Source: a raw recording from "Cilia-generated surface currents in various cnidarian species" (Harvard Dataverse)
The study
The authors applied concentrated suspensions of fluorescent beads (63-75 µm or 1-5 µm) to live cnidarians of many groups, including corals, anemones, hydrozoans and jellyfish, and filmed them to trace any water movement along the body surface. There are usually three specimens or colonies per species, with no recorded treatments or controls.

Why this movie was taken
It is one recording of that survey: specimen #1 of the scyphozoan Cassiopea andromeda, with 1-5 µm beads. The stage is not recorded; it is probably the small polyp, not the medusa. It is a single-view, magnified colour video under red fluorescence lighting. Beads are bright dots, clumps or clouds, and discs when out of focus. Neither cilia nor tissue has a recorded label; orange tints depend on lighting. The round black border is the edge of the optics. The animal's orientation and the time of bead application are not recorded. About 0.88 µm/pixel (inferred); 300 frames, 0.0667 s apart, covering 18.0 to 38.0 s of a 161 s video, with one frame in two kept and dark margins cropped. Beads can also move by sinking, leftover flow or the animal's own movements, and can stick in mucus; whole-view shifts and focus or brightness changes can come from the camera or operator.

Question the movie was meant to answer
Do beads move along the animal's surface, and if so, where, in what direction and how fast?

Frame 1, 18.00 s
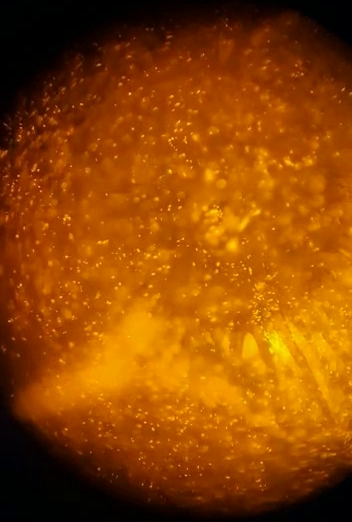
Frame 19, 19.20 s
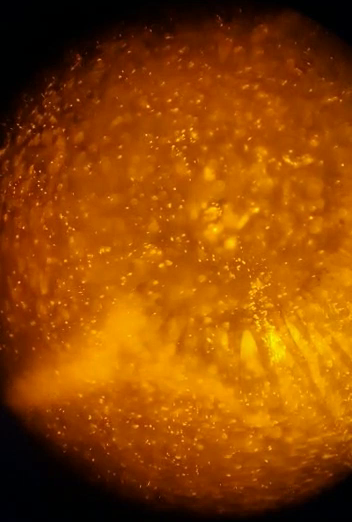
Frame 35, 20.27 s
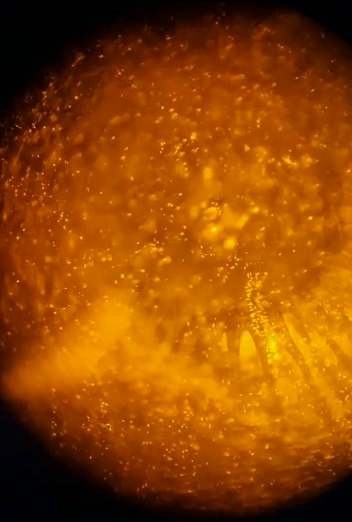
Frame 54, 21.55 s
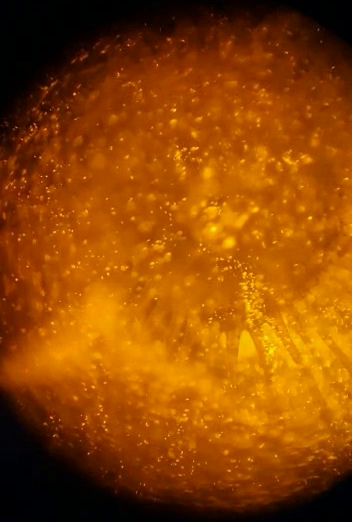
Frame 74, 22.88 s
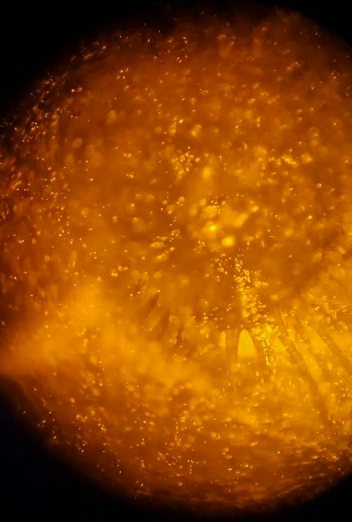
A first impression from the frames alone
Inward transport over the disc runs beside outward transport on one flank. Seen: beads converge on the clump from several sides for the whole 20 s, while sharp beads among the dark slits slip outward, more of them from about 30.5 s. Inference: one shared drift cannot do this. The animal may have separate inward and outward ciliary tracts, or one circulation may be seen at two heights. Established: oral and tentacle ciliary tracts can carry particles in different directions in some cnidarians. Leftover flow around an uneven body, or slow sinking into the gaps, could mimic part of this pattern.

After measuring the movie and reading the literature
Beads move both inward and outward on polyp
In 20 seconds of film of one small Cassiopea polyp, nearly all tracked beads over the disc moved toward its central clump, while most beads in the gaps between tentacles on one side moved away; water parting at the rim or passing side flow could each explain part of this, and the cause was not tested.

The paired motion is real in this movie; its cause is not established, and no control, depth measurement or clear repeat exists. In one small Cassiopea polyp, apparently seen tilted from the oral side, 461 of 517 moving tracks over the disc go toward the central clump, while 59 of 78 in the dark gaps between lower-left tentacle bases and 250 of 273 beyond them go away. Speeds are about 5-6 um/s. Disc and far-flank flow hold for 20 s, and the far outflow is there from the first frame; outward beads in the gaps become commoner from about 28 s, as haze clears. The adjoining lower-right flank goes inward in 230 of 253 tracks.

At the lower-left rim the direction turns over within a short distance. All 23 tracks crossing 80 px from the centre go in; 17 of 25 crossing 120 px go out; between, the two are mixed. The in-plane flow diverges at this rim and converges on the disc, so water must enter the imaged plane at the rim. The likeliest reading, at about even odds, is that water climbing the column parts there, some going to the mouth and some out between the tentacles. That it comes from the column is inferred. Specimen #2, apparently side-on, fits: beads run along the cone and out past the tentacles.

Several measurements count against this. Divergence cannot tell water from below from water from above. Gap beads are blurrier than nearby disc beads but no blurrier than inward beads of the right flank. A passive drift toward the lower left, added to inflow at the mouth, predicts the direction of 95% of far-flank tracks, so that part may be side flow; it fails for the gaps, predicting 22% of 78. Smooth fitted flows also reproduce the average signs. Opposed neighbours are rarer than in shuffled data (5% against 21-24%), so the directions occupy separate places instead of simply overlapping. This leaves an outward ciliary tract possible but untested.

Neither other specimen shows the pair clearly: one is swept by through-flow and the other hides its oral face. A flat view of a tilted animal can make upward flow look outward, and only 20 of 161 s were seen.

The source paper, the nearest I opened, already reports currents from foot to tentacles and mouth in Cassiopea polyps, and two-way discs in anthozoans. Black corals show flow rising to the mouth and spreading to the tentacles. What remains new is a one-sided outflow in one specimen, a modest detail of a known kind.

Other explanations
1. Ambient or leftover side flow plus inflow at the mouth (about 30%). For: the fitted drift points down-left, toward the outward flank; drift plus a central sink predicts the sign of 95% of far-flank and 92% of disc tracks; removing drift cuts outward speeds to under 2 um/s; specimen #3 shows strong through-flow. Against: it predicts the slit sign in only 22% of 78 tracks (observed mean +3.5, predicted -2.2 um/s), underpredicts the far flank (4.9 vs 1.7) and explains only 33% of weighted flow; no decay in 20 s. The model is crude (radially symmetric sink), so a real side flow round an uneven body could do better: fitted polynomial flows of degree 1-3 reproduce the mean signs of disc, slit and far flank (R2 0.10-0.36).
2. Separate outward ciliary tract at that flank's rim or tentacle bases (about 15%). For: spatially segregated directions and a sharp boundary. Against: the adjacent right flank carries 230 of 253 tracks inward; cilia not seen.
3. Sinking into the gaps, or other causes (about 5%). Sedimentation below 1 cm/min is too loose to exclude it. Sinking gives no reason for outflow to 260 px; 44% of slit tracks sharpen, no clear focus trend.
Camera or whole-animal motion does not explain opposite signs, since clump drift is about 0.7 um/s and was subtracted.

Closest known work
Nearest: PMC13111671 (opened in passages; source paper). Same: C. andromeda polyps, beads carried to tentacles and mouth; two-way domains, but in anthozoans. Left as new: in one specimen, outward movement in and beyond the tentacle gaps of one flank while the disc converges.
PMC13319206 (opened in passages; black corals). Same: ciliary flow goes up to the mouth then laterally to the tentacles, so one circulation can hold opposed directions. Differs: anthozoan colonies.
PMC4524682 (opened in passages). Aurelia polyp tentacle cells are ciliated; no polyp particle transport in those passages.
PMC7200650 (abstract only). Ciliary vortices over Porites; no mouth/flank map.
Lewis and Price: seen only as cited in the source paper, not opened.

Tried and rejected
Onset at 30.5 s: rejected; far outflow is present from frame 1, slit rise starts about frame 150 as haze clears.
Depth from focus: inconclusive.
Single drift: cannot give the disc (43% of signs right), but gives far-flank sign (95%).
Claim that outward beads first appear only at the inner gap ends: narrowed. In a check 0 of 59 start at r<85 px and a sector scan found none starting at r<90 with a gain over 10 px, but starts are spread (quartiles 96, 110, 124 px), tracks are short (median 28 frames), and 2 tracks cross r=90 outward.
Overlapping layers: not favoured by the shuffled control.
Specimen #3 after removing drift: mixed, including outward sectors (225-270 degrees, +6.0 um/s, n=43), too sparse on the disc to decide.
Specimen #2's 'outward' count is about its pointed end, probably the foot, so not flow out of the mouth.
Artefacts: a 2D view cannot separate vertical from radial motion, and tilt foreshortens it. Averaging did not create the signs (track counts agree). The 8-px and 4 um/s cut-offs drop slow beads (64% of segments). The excerpt is 20 s of 161 s, so persistence beyond it is unknown.

